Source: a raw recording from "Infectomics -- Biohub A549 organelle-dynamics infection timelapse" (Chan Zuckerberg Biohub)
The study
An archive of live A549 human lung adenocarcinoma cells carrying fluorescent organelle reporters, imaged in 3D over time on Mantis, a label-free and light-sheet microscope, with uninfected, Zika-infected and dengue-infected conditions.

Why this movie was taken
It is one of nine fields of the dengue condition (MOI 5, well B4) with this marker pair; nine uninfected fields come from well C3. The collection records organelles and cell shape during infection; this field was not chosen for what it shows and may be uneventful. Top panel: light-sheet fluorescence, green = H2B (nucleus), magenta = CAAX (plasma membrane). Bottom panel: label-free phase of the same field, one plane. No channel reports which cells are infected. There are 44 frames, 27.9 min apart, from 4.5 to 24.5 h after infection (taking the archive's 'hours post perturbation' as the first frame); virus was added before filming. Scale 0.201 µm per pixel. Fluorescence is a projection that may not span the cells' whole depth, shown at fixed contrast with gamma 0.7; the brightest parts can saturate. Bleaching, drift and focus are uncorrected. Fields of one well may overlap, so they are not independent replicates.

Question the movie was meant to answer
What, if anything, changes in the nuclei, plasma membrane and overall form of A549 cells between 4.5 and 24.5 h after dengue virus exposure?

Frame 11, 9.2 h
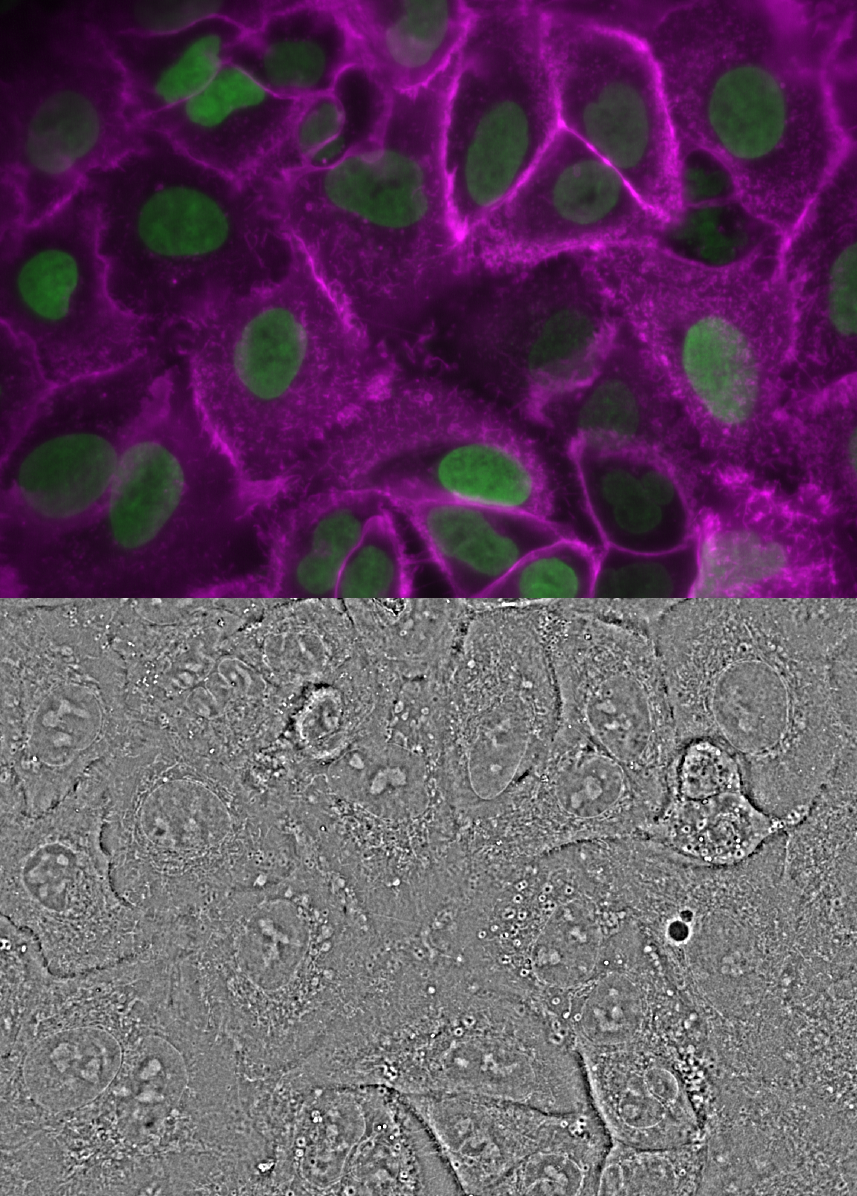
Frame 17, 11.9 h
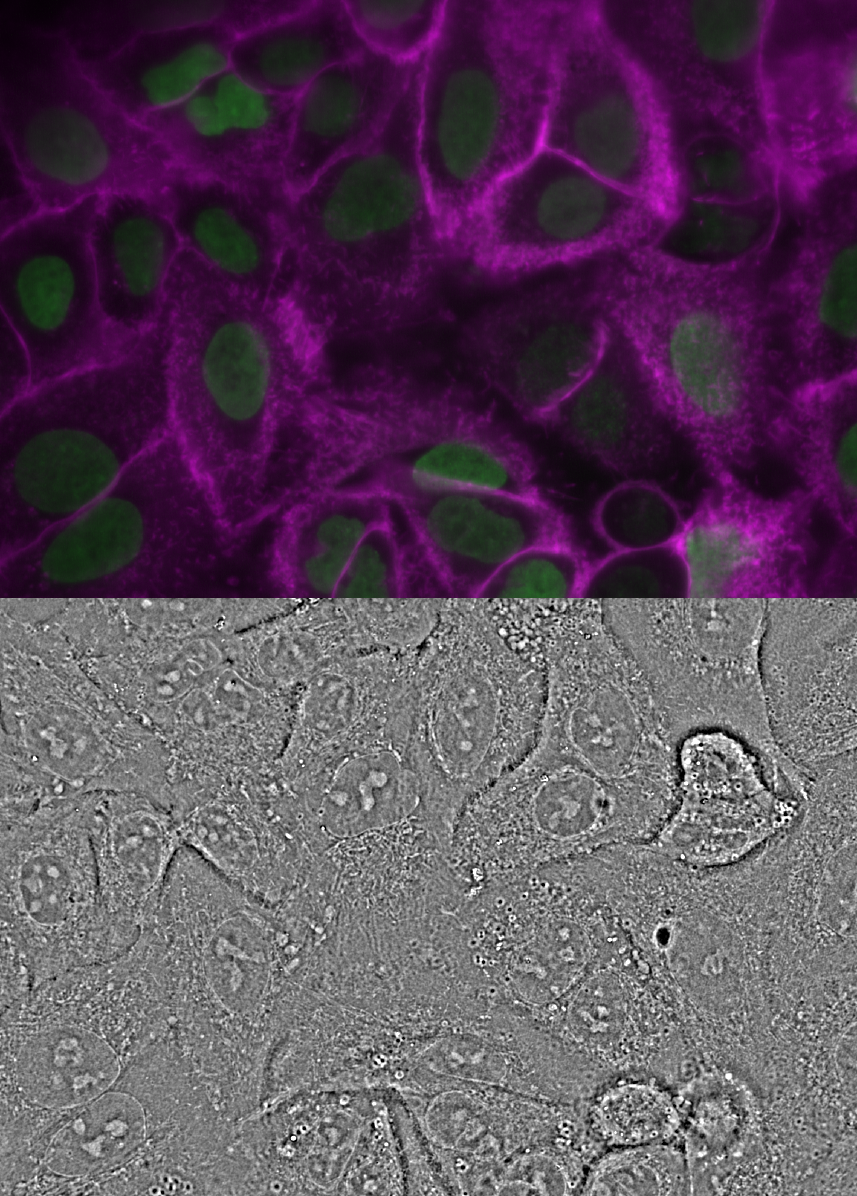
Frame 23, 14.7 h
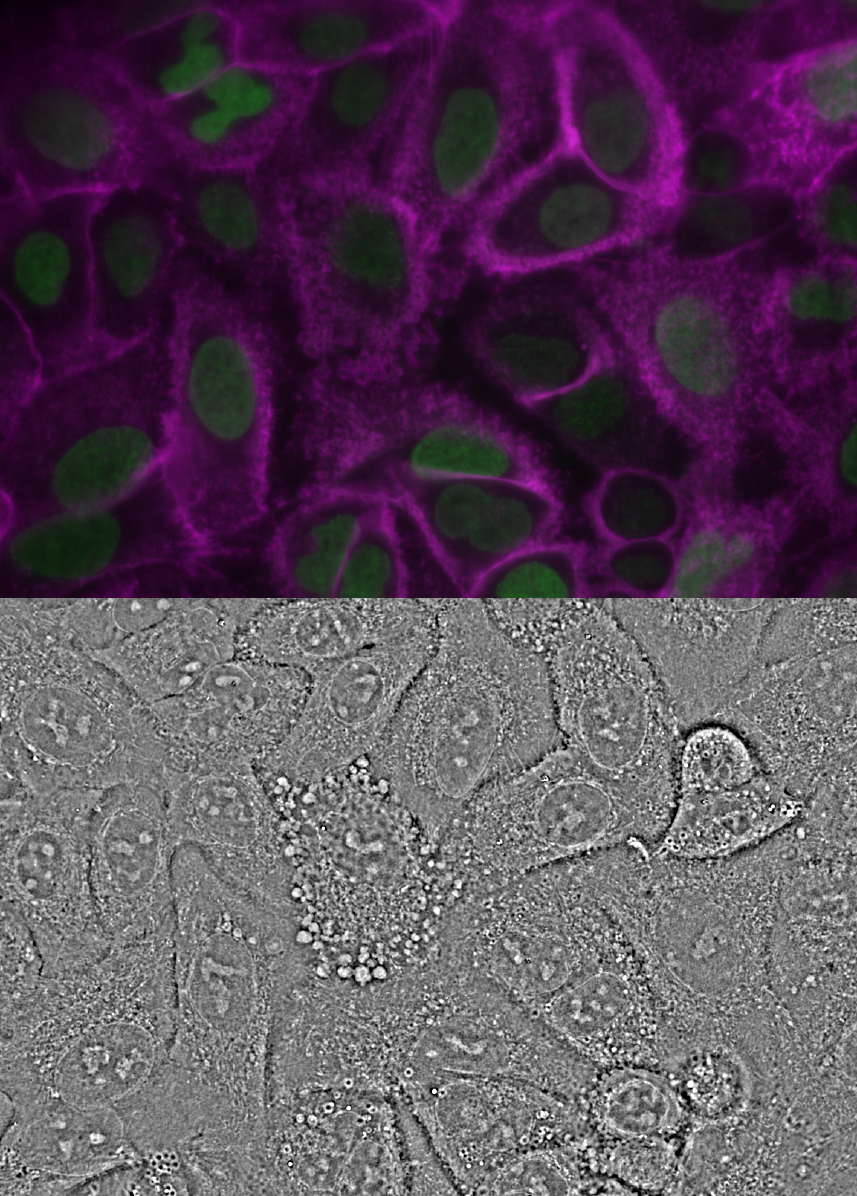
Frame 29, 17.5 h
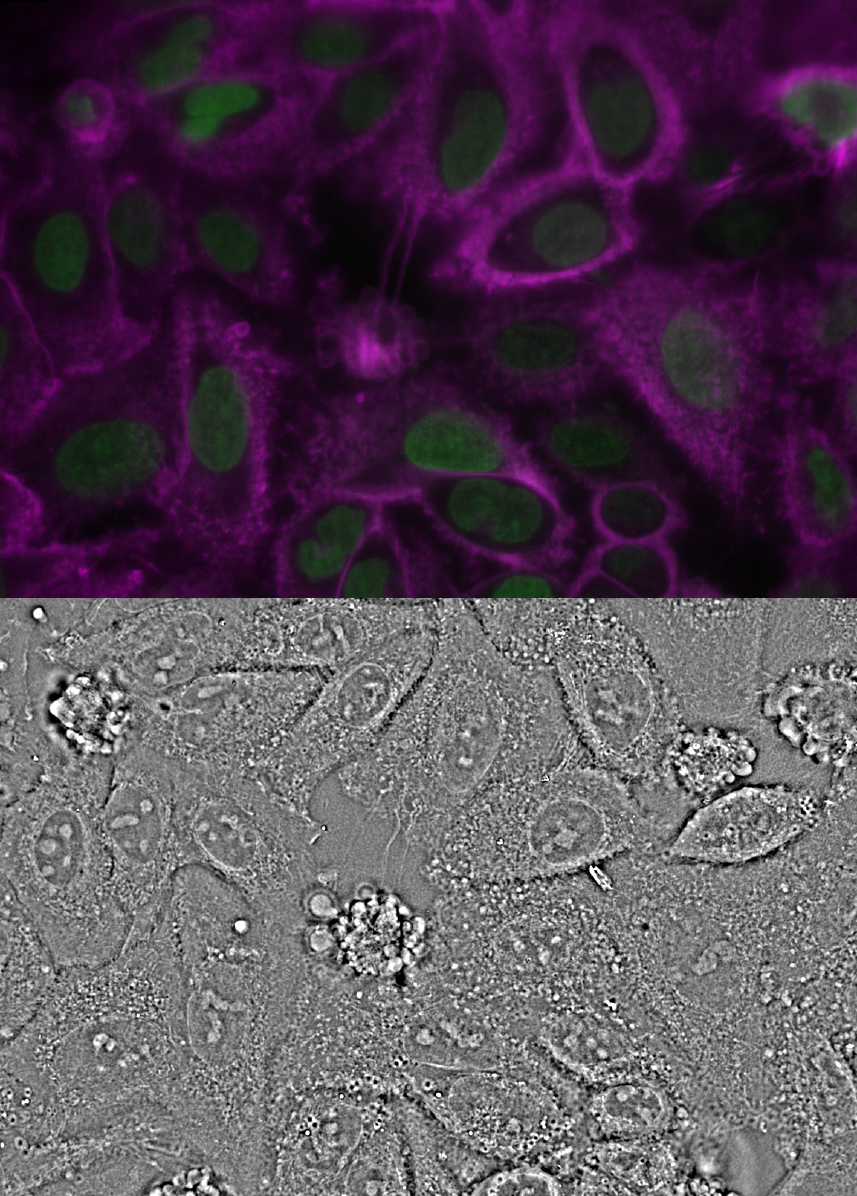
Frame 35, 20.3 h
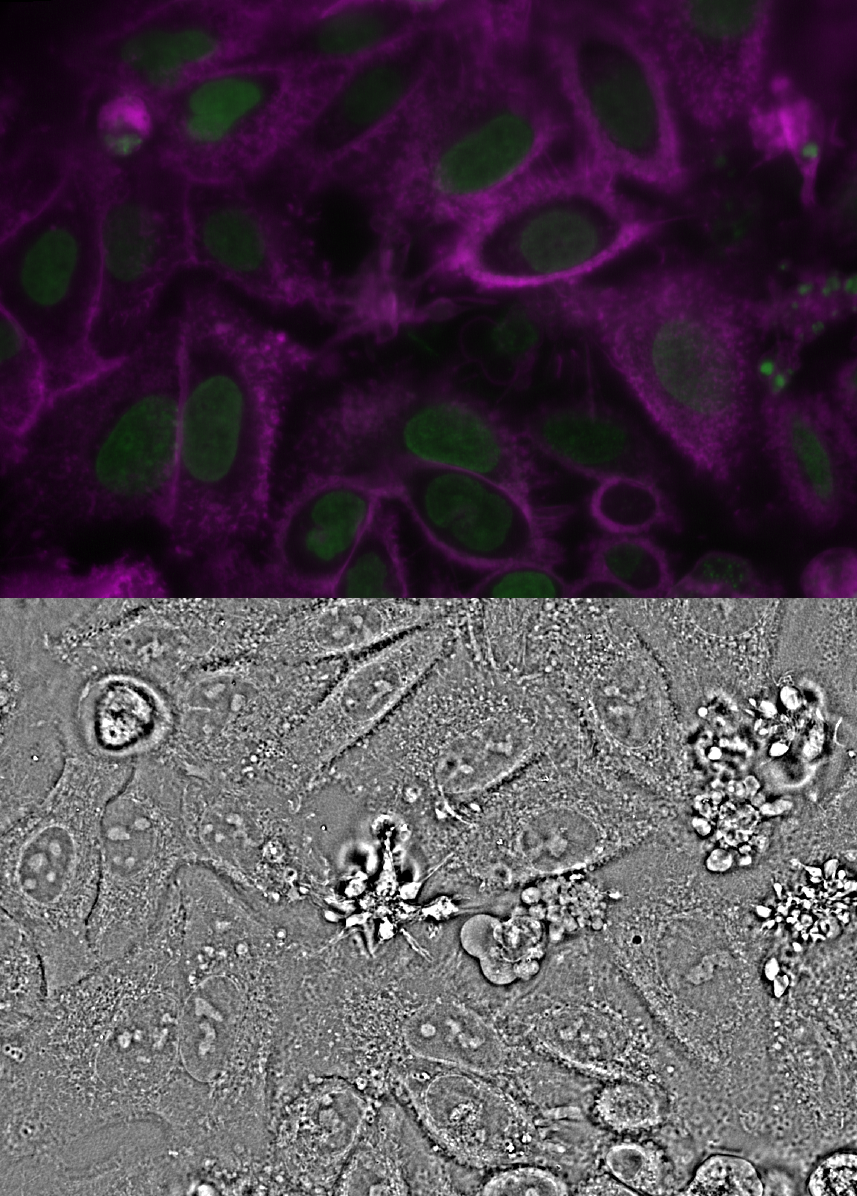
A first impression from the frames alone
About four hours of stable edge blebbing before sudden detachment. Seen: refractile blebs appear at the margin in frame 19 and encircle the cell by frame 23. The footprint and unfragmented nucleus persist until frame 27. By frame 28 the cell is a knot with large hollow CAAX blisters and tethers. Other cells go from flat to fully blebbed within one interval. Established: apoptotic execution is usually fast and blebbing is usually dynamic. Inference: this may be a separate state with a weakened edge cortex but intact adhesions, held below commitment, or another death route. Notes say two uninfected daughters show a similar rim and stay spread.

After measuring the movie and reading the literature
Attached cell bubbles for hours before it collapses
One flat lung cancer cell in a dengue-exposed well carried a rim of membrane bubbles for almost four hours before it suddenly collapsed; rims also lasted for hours on three recently divided cells that did not collapse, two of them never given virus, so a rim alone marks neither infection nor certain death, but why this undivided cell bubbled and died is unknown.

The tests that would separate a harmless bubbling state from slow death (caspase, annexin or dye entry, actin, imaging every 10-30 s) cannot be run on this record, and infection of this cell is unknown. What follows rests on one cell.

A flat, attached A549 cell in a dengue-exposed well becomes edged with small membrane bubbles, stays spread for hours, then collapses between two frames. The vesicles appear in frame 19, occupy most of the outline by 21 and all of it by 23, and the cell is still spread in 27: 3.7 h. They are hollow CAAX rings about 2 um across and leave with the cell when it contracts in frame 28. Two independent channels show them, so the fluorescence projection did not create them. It could, however, put central rings apparently at the surface, hide attachment height, and dim the nucleus; 28-min sampling could make rapid turnover look static.

Individual blebs were not shown to be stable: successive frames match no better than the best random shifts, without a positive control. The nucleus is unfragmented but its H2B area falls from 232 to 169 um2 and its relative brightness from 1.00 to 0.57, perhaps partly optically. The footprint could not be measured.

Three of three other deaths followed here were abrupt, without a whole-edge rim, though one cell first had scattered surface vesicles. Of six cells with an hours-long rim in the opened movies, one, this one, suddenly collapsed. Three did not: a dengue-well cell for about 16 h, its rim thinning at the end, and two uninfected daughters for 4.7 h, whose rings CAAX does not resolve. Two others had unclear outcomes. So a rim alone shows neither dengue nor certain death. But all three survivors had recently divided, and this cell had not: among undivided rimmed cells, 0 of 1 survived.

I therefore only slightly prefer sustained blebbing that does not itself commit the cell to die, with a separate collapse (50%), over blebbing as the slow opening of death (42%). A weakened cortex with intact adhesion, dengue and phototoxicity are untested as causes.

The archive has no paper. The nearest opened paper, PMC10329692, shows recovery from profound blebbing in stressed neuronal cells; PMC5454083 shows living cells blebbing for at least 90 min. What is left is a single-cell sequence: a rim for 3.7 h on a spread A549 cell, then collapse within 28 min. It is a case of a known kind, of modest interest.

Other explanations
1. Slow opening phase of dying (apoptosis or another route): about 42%. For: collapse follows; nuclear area and H2B fall; the right neighbour also has scattered surface vesicles before its death; the only undivided rimmed cell died. Against: 3 of 3 other deaths checked have no whole-edge rim; three post-mitotic cells keep rims without collapse.
2. Dengue as the cause: untested, about 10% (it could act through either reading, so it is not exclusive). No infection reporter, one well per condition, 1 cell; rims occur in an uninfected well.
3. Debris on or beneath the cell: under 5%. CAAX rings follow the outline and leave with the cell.
4. Internal vacuoles: under 10% for the rim. Vesicles are phase-bright like nucleoli and project at the edge; some central rings may be internal.
5. First reader's weakened edge cortex with intact adhesion: compatible, untested; neither actin nor adhesions are marked.
6. Phototoxicity as trigger: possible, untested. Mean green level falls from 59 to 13.

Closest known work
Nearest opened: PMC10329692 (passages). Stressed neuronal lines show blebbing and nuclear condensation after about 3 h of ethanol and recover after washout. Same: blebbing is not a point of no return. Differs: neuronal lines, applied stressor, recovery tested.
PMC5454083 (opened, passages): GnRH-induced blebbing in living gonadotrope cells lasts at least 90 min, about 2-3 blebs/min, needs ROCK. Same: long blebbing without death. Differs: hormone, cell type, fast sampling; a lasting population can consist of short-lived blebs.
PMC10778383 (opened, abstract passage only): only a subset of HT1080 cells bleb, biased to edges poor in vimentin. Same: heterogeneity. Differs: induced.
PMC6391022 (not opened, opening only): blebs occur in migration, spreading, cytokinesis and apoptosis.
PMC6249643 (not opened): label-free virus cytopathic effects, other viruses.
PMC9640912 (not opened): single-cell live dengue imaging of the ER.
Left as new: only the sequence in one A549 cell, a whole-edge rim for 3.7 h while spread and then collapse within one 28-min interval.

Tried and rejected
Footprint segmentation merged neighbouring cells; the hull of detections depends on how many are detected and gives no footprint. Frame-to-frame bleb matching gave no evidence of individual persistence, but has no static positive control. Whole-field vesicle counts rise in dengue fields (main 54 to 352) and also in uninfected ones (other7 30 to 165; other6 31 to 135), mixing debris, granules and blebs, so were not used. Mitosis before onset checked and not seen. Searches for prolonged blebbing before detachment found no direct match. No calls remained for a further test at revision. The earlier draft's 65% for the non-committing state was lowered because every clean survivor was post-mitotic.

